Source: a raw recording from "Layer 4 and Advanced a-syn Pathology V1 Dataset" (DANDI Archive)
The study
Alpha-synuclein preformed fibrils, which seed Lewy-like aggregates, were injected into mouse primary visual cortex (V1), and neuronal calcium was later imaged there in living mice. Control mice cannot be told apart in the files.

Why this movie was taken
It is one of many recordings collected to follow layer 4 activity 3-6 months after injection, and was not chosen for what it shows. Scnn1a-Cre:GCaMP8s mouse 1238, V1, 5 months after injection (fibrils or control not stated). The run is labelled DG, read as drifting gratings; stimulus times are not stored. Two-photon imaging of GCaMP8s, targeted mainly to layer 4 excitatory neurons, brighter when they fire; it does not label aggregates. Left: fluorescence, fixed contrast. Right: same field, dF/F above each pixel's 30th percentile in this clip, 0% (black) to +61% (white); fine speckle is noise, embossed edges are tissue motion. Excerpt of raw frames 137-736 of 1500 (10 Hz), 4 averaged per frame: 150 frames, 0.4 s apart, 0-59.6 s from clip start. Frames rigidly aligned (largest shift 2 px), smoothed and downsized; bleaching not corrected. Scale not recorded; view may be rotated or mirrored.

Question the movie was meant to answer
Which labelled cells, if any, change in calcium fluorescence during the visual stimulation run, when, and are the changes shared or separate between cells?

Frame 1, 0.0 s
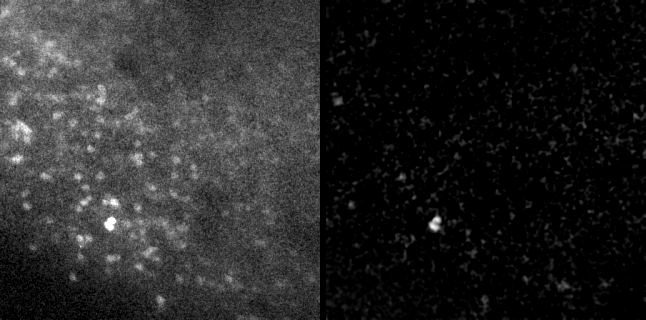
These are excitatory neurons of mouse visual cortex, mostly layer 4 cells, which receive visual drive from the thalamus and pass it to other layers, chiefly layer 2/3. When such a neuron fires, calcium enters through voltage-gated channels and binds GCaMP8s, so its cell body brightens; pumps and exchangers then clear the calcium, and the signal fades within a second or less unless firing continues (in mouse V1 this sensor's median half-decay after a visual stimulus was 0.14 s, PMC10060165). In another study about 90% of layer 4 neurons responded to gratings, each favouring some orientations and directions (PMC7092962), so each grating should recruit its own subset. The run asks which cells respond and whether they do so together, in cortex that may or may not carry seeded synuclein aggregates, which this sensor cannot show.

At the start most of the population is near its own baseline. Dozens of somata are visible against hazy neuropil, crowded toward one side of the field, probably because the imaging plane or expression is uneven, yet nearly all are dark in dF/F. The clear exception is a compact two-lobed source, brightest in both panels and well above its baseline: probably two touching active somata, or one unevenly filled cell. Its calcium was already raised when the clip opened, so the onset is unseen. A few other cell-sized spots are only weakly elevated. Activity is therefore sparse, and without stimulus times it cannot be called visually evoked.

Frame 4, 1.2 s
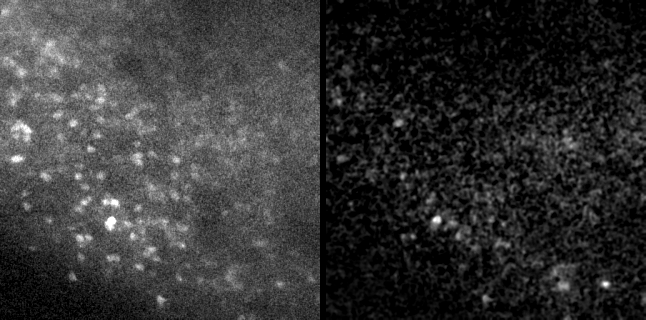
A few neurons now raise their calcium separately, so activity stays sparse but passes between cells. In the thinly labelled part of the field, far from the first active pair, one soma climbs from near baseline to one of the brightest dF/F spots by 1.2 s. A stepwise rise like this probably reflects repeated spikes adding calcium faster than it is cleared. A broader patch beside it rises more weakly, and a small soma in the crowded region brightens only at the end. Close to the original pair, a neighbouring source appears at 0.8 s and is weaker by 1.2 s.

The two lobes of that pair now part ways: both dim, then one recovers while the other stays low, which favours two touching neurons over one unevenly filled cell.

A faint, diffuse rise also covers much of the field at 1.2 s, after a similar rise and fall at 0.4–0.8 s. Quiet cell bodies and the neuropil around them change together by about the same fraction, as an overall brightness change would produce; shared input to the neuropil is not needed to explain it.

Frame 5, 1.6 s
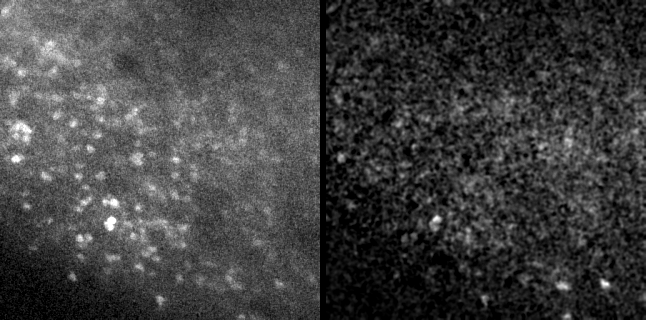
The somata keep to separate time courses while the whole field brightens around them. The diffuse rise strengthens to about 7% above the field's usual level, and quiet cell bodies gain by the same fraction as neuropil. That is what an overall brightness change would do; dendrites and axons receiving common input would raise the neuropil alone and leave quiet somata no more distinct. An excess of only a few percent in the thinly labelled region remains, which local input, out-of-focus neurons or a slight focal shift could supply.

Among individual neurons, the strongly active soma in the thinly labelled region stays high, which probably means it is still firing. Beside it, the broad patch has given way to a compact, cell-sized signal, so at least one neuron there is active. The small soma that had just brightened in the crowded region is already weaker, as after a short burst, while another at that side's edge stays modestly raised. Of the original pair, one lobe remains raised but dimmer.

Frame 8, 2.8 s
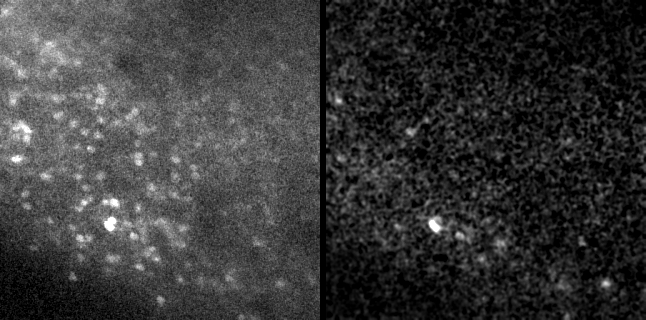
Individual neurons keep their own schedules while the field-wide brightening passes. The diffuse signal peaks about 12% up at 2.0 s, weakens by 2.4 s and is almost gone from the thinly labelled region by 2.8 s. Quiet somata rise and fall with the neuropil in proportion, so a brightness change explains it better than a wave of common input.

The original pair does the opposite: it is weak at 2.4 s, then becomes the strongest signal in the field at 2.8 s. Nearly all of that jump is in one lobe, the one that had stayed low at 1.2 s, which roughly triples while its partner rises only modestly. A fresh burst in one of two touching neurons is the likely cause. Adjacent somata peak earlier, at 2.4 s, and are fading as the pair rises, so even close neighbours are not synchronous.

The active soma in the thinly labelled region holds until 2.4 s and then dims, as calcium clearance overtakes entry. A soma near the crowded edge rises by 2.4 s and persists.

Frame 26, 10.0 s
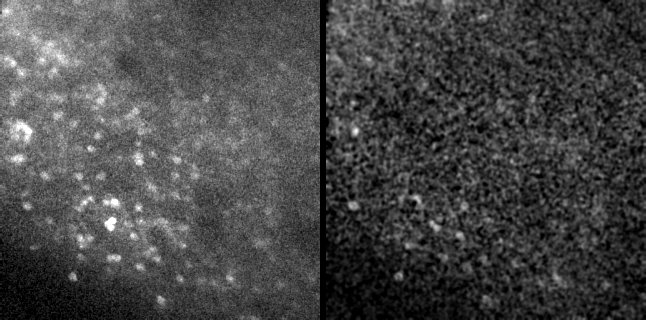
Activity keeps passing between small sets of neurons. The active pair stays raised at 4.0 s, but by 5.2 s only one lobe is strong. It fades through 7.6 s, and the other lobe, quiet at 7.6 s, carries the weak signal at 10.0 s. These separate time courses again favour touching neurons over one unevenly filled cell.

The soma in the thinly labelled region is still high at 5.2 s and falls only by 7.6 s, so its earlier dimming was not the end of its activity; renewed firing probably sustained it. Two somata near the pair are bright together at 6.4 s, but one appears only around then while the other has been raised since about 3 s, so they overlap without sharing an onset. Another soma nearby and one near the crowded edge also fire between 5.6 and 7.2 s. A different, isolated soma peaks at 7.6 s and fades over about 1.5 s, longer than one brief burst would last, so some spiking probably continues.

The field is brighter at 4.0 s, dimmer at 7.6–8.8 s and about 10% up at 10.0 s, without matching strong somatic activity. Quiet cell bodies follow in proportion, so a brightness change is the likeliest cause; edge-like contrast around some cells at 10.0 s suggests slight tissue movement too.

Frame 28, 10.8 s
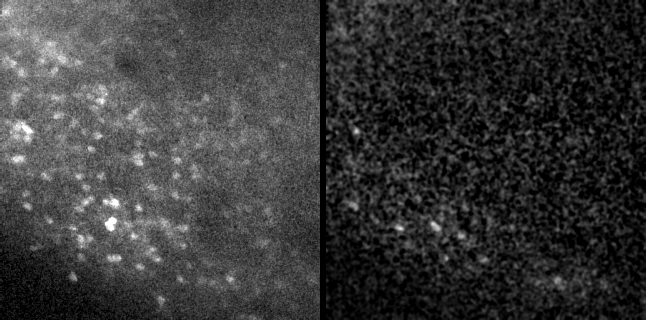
A few neurons keep their calcium raised while the diffuse signal subsides within 0.8 s. The field dims at 10.4 s and again at 10.8 s, and the edge-like contrast around cells near the active pair disappears with it. Cell bodies that are not active lose brightness along with the neuropil, so a passing brightness change, perhaps with slight tissue movement, fits better than the end of a common input.

The somata do not follow this fall as one. One lobe of the original pair strengthens and is among the strongest signals at 10.8 s, so it is probably firing. A close neighbour is clearest at 10.4 s and loses little by 10.8 s beyond what the dimming field removes. A small soma on the pair's other side, active at 5.6–7.2 s, stands out again at 10.8 s, a new rise against the falling background. Several weaker cells fade. A soma on the thinly labelled side stays modestly raised, with local haze that could be its processes or out-of-focus neighbours.

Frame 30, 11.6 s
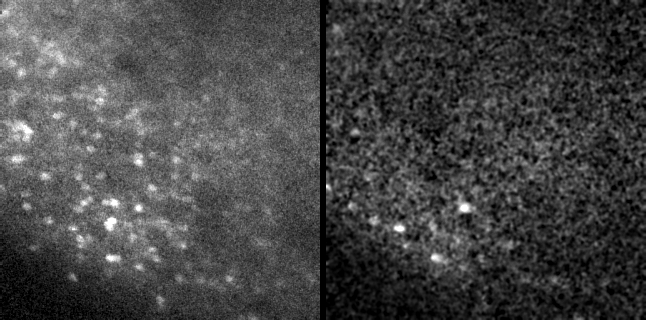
A new set of neurons takes over. The small soma beside the original pair, noted at 10.8 s, keeps climbing and is among the field's strongest signals by 11.6 s, probably because continued spiking adds calcium faster than it is cleared. Two other somata, on different sides of the pair, are near baseline at 11.2 s and very bright at 11.6 s, as expected from abrupt bursts. Meanwhile the pair's signal, still raised at 11.2 s, drops to a weak residue, and the soma on the thinly labelled side also fades.

The field brightens by several percent between 11.2 and 11.6 s, slightly more in a broad band through its middle. Quiet cell bodies brighten nearly in proportion, so this is mostly an overall brightness change; several dim cells become a little less distinct, so a small focal shift may add to it. Neither comes close to the three- to four-fold jump in the two new somata, so firing is the better explanation for them, and the soma already rising before the shared change is the firmest case.

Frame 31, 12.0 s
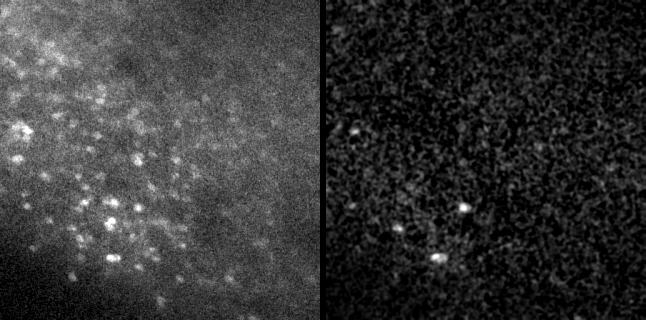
The active neurons keep their calcium raised although the field dims sharply within 0.4 s. Inactive cell bodies dim with the neuropil across the field, so a brightness change, not the end of a common input, is the likely cause; the speed alone would not decide it, because GCaMP8s can lose most of its signal in 0.4 s (median half-decay 0.14 s in mouse V1, PMC10060165). The somata outlasting the drop makes firing the better explanation for their signals.

Those neurons now diverge. The soma on the thinly labelled side of the original pair stays strong, probably through continued spiking, while the one toward the dark corner dims, as clearance overtakes entry. Beyond the pair, the third signal expands from one lobe into its neighbour, and both lobes also stand out in raw fluorescence. The neighbouring lobe was bright without its partner at 6.4 s, so this is probably a second, touching neuron joining later. A soma in the bright edge cluster remains raised, while the original pair stays quiet.

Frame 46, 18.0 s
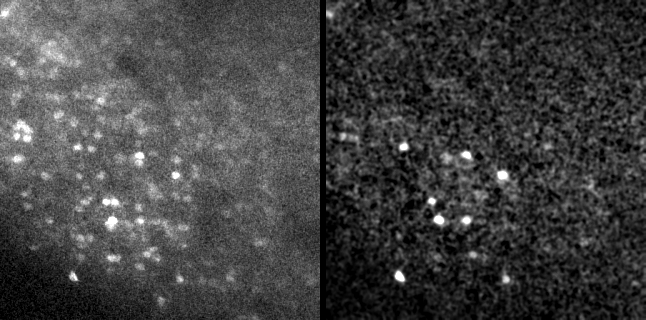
Layer 4 activity now changes hands and then builds into the largest co-active set so far. By 12.8 s most signals have decayed, but one lobe of the two-lobed source beyond the original pair stays strong from 11.6 s to about 16 s, far longer than the sensor's decay, so that neuron probably keeps firing. Its partner joins only briefly around 14.0 s. By then two somata on the thinly labelled side and one near the dark corner's margin have also risen; these fade over the next few seconds.

By 16.0 s a different group is taking over. The original pair, its neighbour toward the thinly labelled side and two more distant somata are raised together, and most remain so at 16.8 s, when the neuropil is almost dark, so firing explains them better than tissue movement. At 18.0 s they are still bright, although only one lobe of the pair is left, and at least three others have joined, including a soma by the dark corner that was near baseline at 16.8 s.

Overlapping activity for about 2 s suggests renewed spiking under common drive, possibly a grating these cells prefer, but their staggered onsets argue against one synchronous event. Edge-like streaks in the bright cluster at 18.0 s hint at slight movement there.

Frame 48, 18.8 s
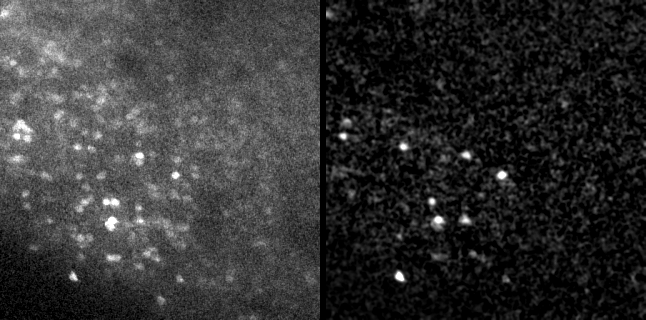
The co-active set holds together while the field around it dims, so sustained firing in these neurons remains the best explanation. The neuropil falls at 18.4 s and is nearly dark by 18.8 s, yet the soma by the dark corner, the brightest soma on the thinly labelled side and several between them stay strongly raised; the slight dimming of some is no more than the field's own. About nine or ten cells are well above baseline at once, the most in the clip so far. Single bursts would probably have faded more, so a shared drive such as a preferred grating is still plausible, though untested without stimulus times.

Membership is already shifting. In the bright edge cluster, the streaks of 18.0 s give way to two compact somatic signals at 18.4 s. One then weakens while the other persists, so at least part of that change was probably firing and not just movement. The weak soma nearest the thinly labelled margin beyond the pair fades by 18.8 s. The pair's second lobe reappears faintly, as if that neuron is starting to fire again. The pair's neighbour changes outline but keeps most of its signal; slight movement could contribute there.

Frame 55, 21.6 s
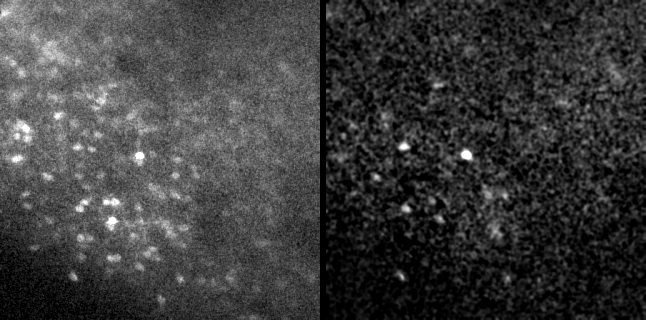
The co-active set breaks up, with most of its neurons falling quiet on separate schedules while a few keep firing. The soma by the dark corner has already lost about half its signal by 19.2 s and is nearly quiet by 20.0 s, whereas the brightest soma on the thinly labelled side declines more gradually and is near baseline by 20.8 s. In the original pair the second lobe brightens briefly at 19.2 s, and the main lobe outlasts it and their neighbour, then fades to a weak residue. These unequal decays probably reflect spiking that stops at different times in different cells.

At 20.0 s somata and neuropil dim together by roughly a tenth, so much of that near-silence is a field-wide brightness dip. One soma midway toward the thin region had dropped at 19.2 s but is rising again beneath the dip, and by 20.8–21.6 s it is among the strongest signals, including when the background is low, so renewed firing is likely. Another member stays strong throughout, apart from a short fall at 20.4 s. A soma near the pair, quiet before, rises by 20.8–21.2 s. The patchy haze at 21.6 s is a few percent stronger in the thin region and could be local input or movement.

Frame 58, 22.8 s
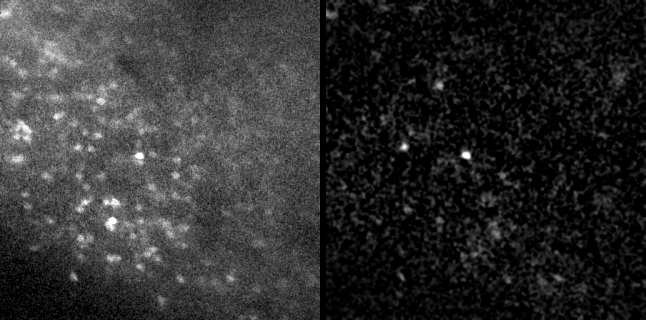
Activity narrows to a few neurons, the most persistent of them midway toward the thinly labelled region. Its calcium, strongly raised since 20.8 s, stays high through 22.8 s even as the background falls, so continued or repeated spiking is more likely than slow clearance after one burst. The other long-active soma on the crowded side also remains raised, a little lower at 22.0–22.4 s and recovered by 22.8 s, so it too is probably still firing.

The soma near the original pair that rose at 21.2 s is already weak by 22.0 s, as after a brief burst, and the weak signal near the dark corner also fades; the pair itself keeps a small, steady residue. A more distant soma strengthens modestly by 22.4 s and persists, so the survivors still do not act as one.

Diffuse signal lingers in the thinly labelled neuropil, a few percent above the rest of the field, then drops by 22.8 s while these somata outlast it. Because this excess is regional, local input could contribute, but slight movement or focal tilt could also explain it.

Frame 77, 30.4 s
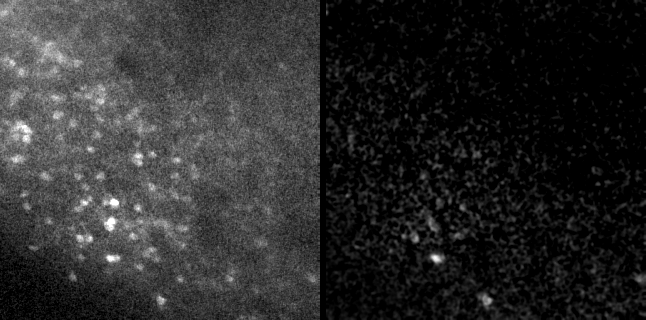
Activity now moves from the mid-field neurons to a group near the dark corner's margin, falls almost silent, then restarts there in fewer cells. The midway soma looks weak at 24.0 s mainly because the whole field is dim then; it stays raised to about 24.8 s and is faint by 25.2 s, as clearance overtakes calcium entry. Its crowded-side companion falls by about half at 24.0 s.

At 25.2 s one lobe of a two-lobed source near that margin rises with a few weaker neighbours. By 26.4 s both lobes dominate the field, and a soma in the thinly labelled region is also modestly raised. A soma between the margin and the thin region fires briefly at 27.2 s. At 28.0 s almost everything is at baseline. Firing has largely stopped, but the field also drops about 13% below its usual brightness, the deepest dip of the clip so far, which makes the silence look more complete than it is.

The first lobe is weak at 29.2 s and strong from 29.6 to 30.4 s, while its partner rises about half as much and fades, which favours two touching neurons over one cell. A separate soma farther along the margin also rises. Its partly overlapping activity could reflect shared drive, though stimulus timing is unknown.

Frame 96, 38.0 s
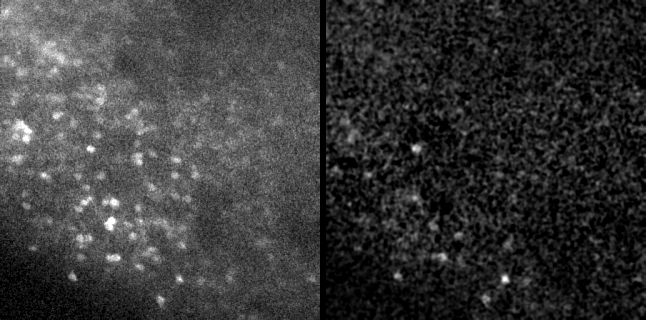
Activity passes from the dark-corner source to the original pair, thins out, then returns to the pair and to scattered neurons. As the strong lobe near the margin weakens, one lobe of the original pair fires at 30.8 s without the other and declines over the next 2 s. By 32.8 s almost every soma is at baseline. The exception is a soma at the far edge of the thin region, which stays clearly raised from about 31 to 36 s, probably through sustained firing, though its edge position makes it less secure.

At 34.4 s several somata are weakly raised, and at 34.8 s the one along the thin-side margin fires briefly. By 35.6 s the same lobe of the pair is the brightest source, so another burst there is likely. It is much weaker by 36.8 s but rebounds at 37.2 s. Firing of one lobe while the other stays low shows them to be separable, most simply two neurons.

At 38.0 s a mid-field soma is active again after a similar episode at 34.4 s, and the thin-side margin soma is strong once more. At the dark-corner source the other lobe is now weakly raised, again favouring two neurons. The renewed field-wide haze is probably a brightness change; these cells stand clearly above it, so they probably fired.

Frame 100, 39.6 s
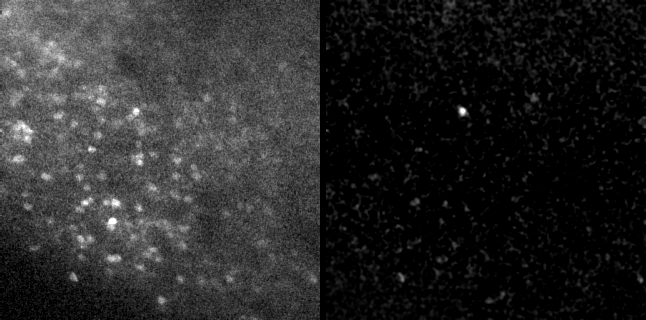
Activity hands over from several fading neurons to one soma where the crowded and thinly labelled regions meet. That soma is near baseline at 38.4 s, appears at 38.8 s and climbs to become by far the strongest signal at 39.6 s, also brightening in raw fluorescence. Its stepwise rise probably reflects repeated spiking, with calcium entering faster than it is cleared.

The thin-side margin neuron fades within about 0.8 s, as after a short burst, whereas the mid-field soma declines more slowly. At the dark-corner source, the partner lobe joins at 38.4 s and both are nearly gone by 39.2 s; the staggered start still fits two touching neurons, now briefly co-active.

Diffuse signal returns at 39.2 s, then collapses across the field by 39.6 s. So broad and fast a drop suggests a brightness or focal change, which may exaggerate the other cells' final dimming. The new soma rises against it, making firing the best explanation, though a visual trigger remains untested.

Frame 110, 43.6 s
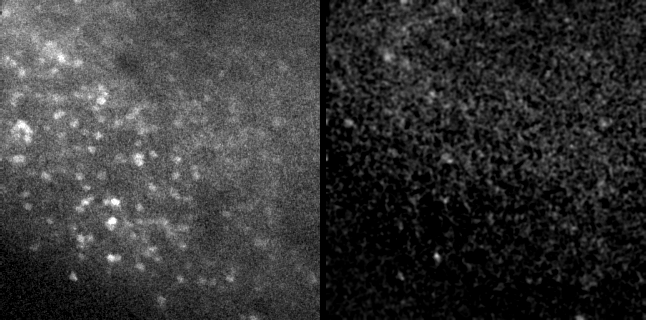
Activity passes from the soma where the crowded and thin regions meet to weaker, separately timed neurons, and then to a group that starts together. That soma is still strong at 40.0 s, faint by 40.4 s and gone by 40.8 s, so its firing probably stopped and calcium clearance took over. The mid-field soma active since 37.6 s has kept a weak signal and, with its stronger neighbours silent, becomes the clearest cell at 40.8 s before fading by 41.6 s.

In the bright edge cluster, a broad patch at 41.6 s narrows to one compact soma that stays raised through 42.8 s and weakens by 43.6 s. The persisting soma is probably firing; the early patch may include neighbours, neuropil or movement. At the dark-corner source one lobe leads at 41.2–41.6 s and the other takes over from 42.4 s, again behaving as two neurons. A separate soma beyond it is raised around 42.4 s and declines by 43.6 s.

At 43.6 s several somata rise within one 0.4 s step: a group in a hazier cluster near the field's edge, the soma at the border beside it, and one far off in the thin region. Haze appears in the same half of the field, so regional input could drive both, but the other half dims at that moment, and a tilted focal shift could also be involved.

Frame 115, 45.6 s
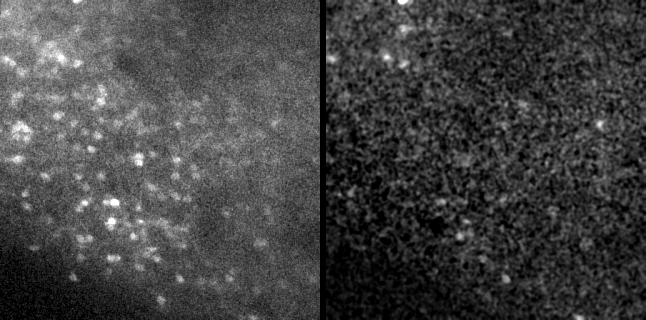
The set that began to rise at 43.6 s keeps building, while the dark-corner source falls quiet. The lobe near the dark corner stays strong at 44.0 s and is faint by 44.4 s, as when spiking stops and calcium clearance takes over. The field is also about 4% dim at 44.0–44.4 s, so the apparent near-silence hides cells that are already active.

The soma at the field's border, already rising at 44.0 s, climbs in steps and is very bright from 44.8 to 45.6 s. It also stands out in raw fluorescence, so sustained firing is likely, though at the border slight movement could add to it. Several somata in the hazier edge cluster beside it, separate from the edge cluster active earlier, stay raised throughout and become clearest from 45.2 s. A neuron far off in the thin region follows the same course. Two somata toward the dark corner rise at 45.2 s and are weaker by 45.6 s, as after brief bursts.

The near-simultaneous start and long overlap of distant cells could reflect shared drive. The accompanying haze reaches about 8% at 45.6 s and extends even into the dark corner; quiet cell bodies follow in proportion, so it is mostly a brightness change.

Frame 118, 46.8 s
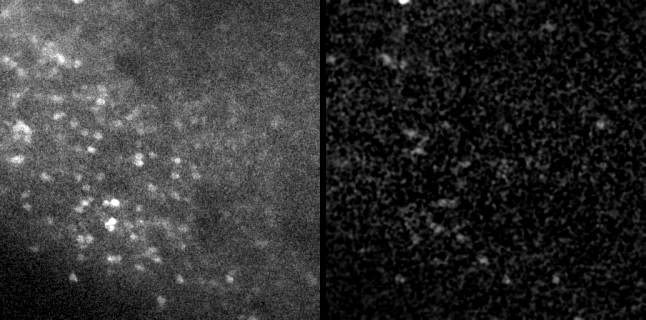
The edge set now winds down, leaving one soma persistently active. The soma at the field's border beside the hazier cluster stays near the top of the scale through 46.8 s while the background falls away, so sustained firing remains likely, though border movement is still not excluded. In that cluster, one soma holds through 46.4 s before weakening, while another nearby has almost faded. The thin-region neuron stops climbing and dims gradually, yet still stands out at 46.8 s; its calcium probably clears while a few spikes slow the decline.

Near the dark corner, a different soma is weakly raised at 46.0–46.4 s and gone by 46.8 s, as after a brief burst. A few mid-field sources appear weakly, but their irregular outlines could reflect slight movement.

The haze drains first from the dark-corner half and is nearly gone everywhere by 46.8 s. Most of the fall is shared by quiet cell bodies, as in a brightness change; the few percent by which the two halves differ leaves room for regional input or a tilted focal shift.

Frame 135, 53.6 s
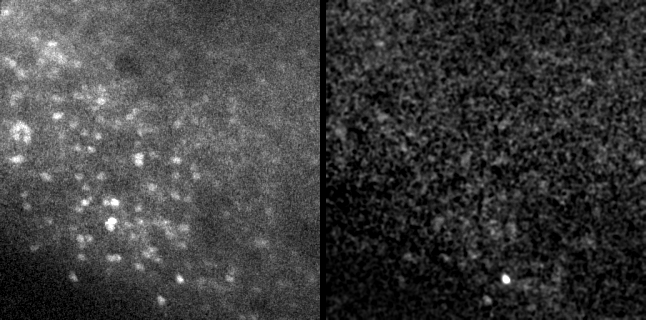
Activity restarts around the original pair, spreads through a co-active set along the dark corner's margin, then falls nearly silent before one neuron fires. The long-active border soma has fallen to about half by 48.0 s, when one lobe of the original pair, its thin-side neighbour and one lobe of the dark-corner source are raised.

That lobe of the pair is strongest at 48.0 s with its partner silent and is weak by 49.2 s; at 50.4 s both lobes are moderately raised, so the second episode includes the partner. Their neighbour stays raised throughout, declining slowly. A thin-region soma peaks around 48.8–49.2 s. By 50.4 s at least three somata along or near the dark-corner margin are strong; the one by the dark corner fades by 51.2 s, but one farther along remains bright, probably through continued spiking. The overlap could reflect shared drive, but the onsets and decays are staggered.

Somata and neuropil are low together around 52.0–52.4 s, and the field dips up to 13% below its usual brightness, which deepens the quiet. At 53.6 s a soma between that margin and the thin region is bright in dF/F and in raw fluorescence, so firing is likely. The returning haze is probably a brightness change, since quiet cell bodies follow it.

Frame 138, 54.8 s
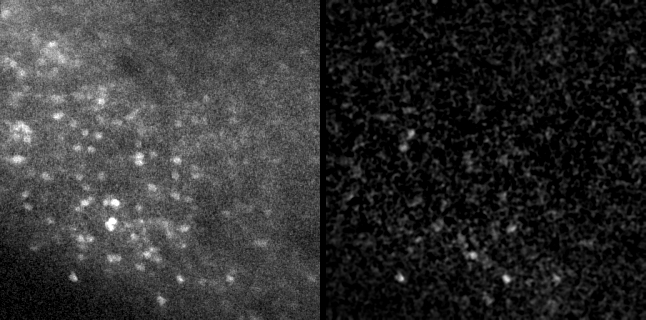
One neuron keeps firing while its neighbours take turns, and the field-wide signal again falls without taking the somata with it. The soma between the dark-corner margin and the thin region stays near the top of the scale through 54.4 s and is clearly dimmer by 54.8 s. That plateau probably reflects repeated spiking, with clearance overtaking entry as firing slows.

A soma on the thin-side margin is raised around 54.4 s and gone by 54.8 s, as after a brief burst. The soma by the dark corner, barely detectable at 54.4 s, rises modestly by 54.8 s. A mid-field soma also strengthens, and two small neighbouring sources toward the bright cluster persist from 54.4 s.

Between 54.4 and 54.8 s neuropil and quiet cell bodies dim together by about 6%, as in an overall brightness change. Cells rising against that drop are the firmest evidence for new firing, though a visual trigger remains unknown.

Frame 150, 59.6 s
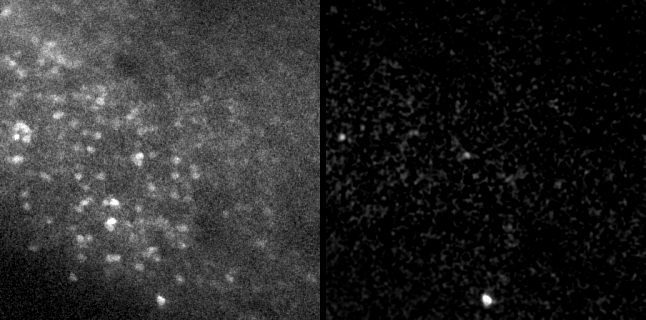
Firing restarts after a near-silent dip and ends concentrated in one neuron. At 55.6 s somata and neuropil are dark together, about 9% below the field's usual brightness, which deepens a real lull. By 57.2 s the soma between the dark-corner margin and the thin region is strong again, with the soma by the dark corner and a weaker one toward the thin side. Common drive could reactivate this partly repeated set.

From 57.6 s one soma in the bright edge cluster surges in both dF/F and raw fluorescence, with a halo of neighbours or neuropil. It peaks around 58.0–58.4 s and declines slowly through 59.6 s, slower than the sensor's decay, so some spiking probably continues. Meanwhile the isolated soma near the field's edge along the dark-corner margin, a dominant cell at about 50 s, climbs again from 58.0 s to become the strongest signal at 59.2–59.6 s while the field dims, so repeated spiking is likely.

Across the clip, neurons mostly fire in staggered, partly overlapping sets; whether gratings drive them remains untested.

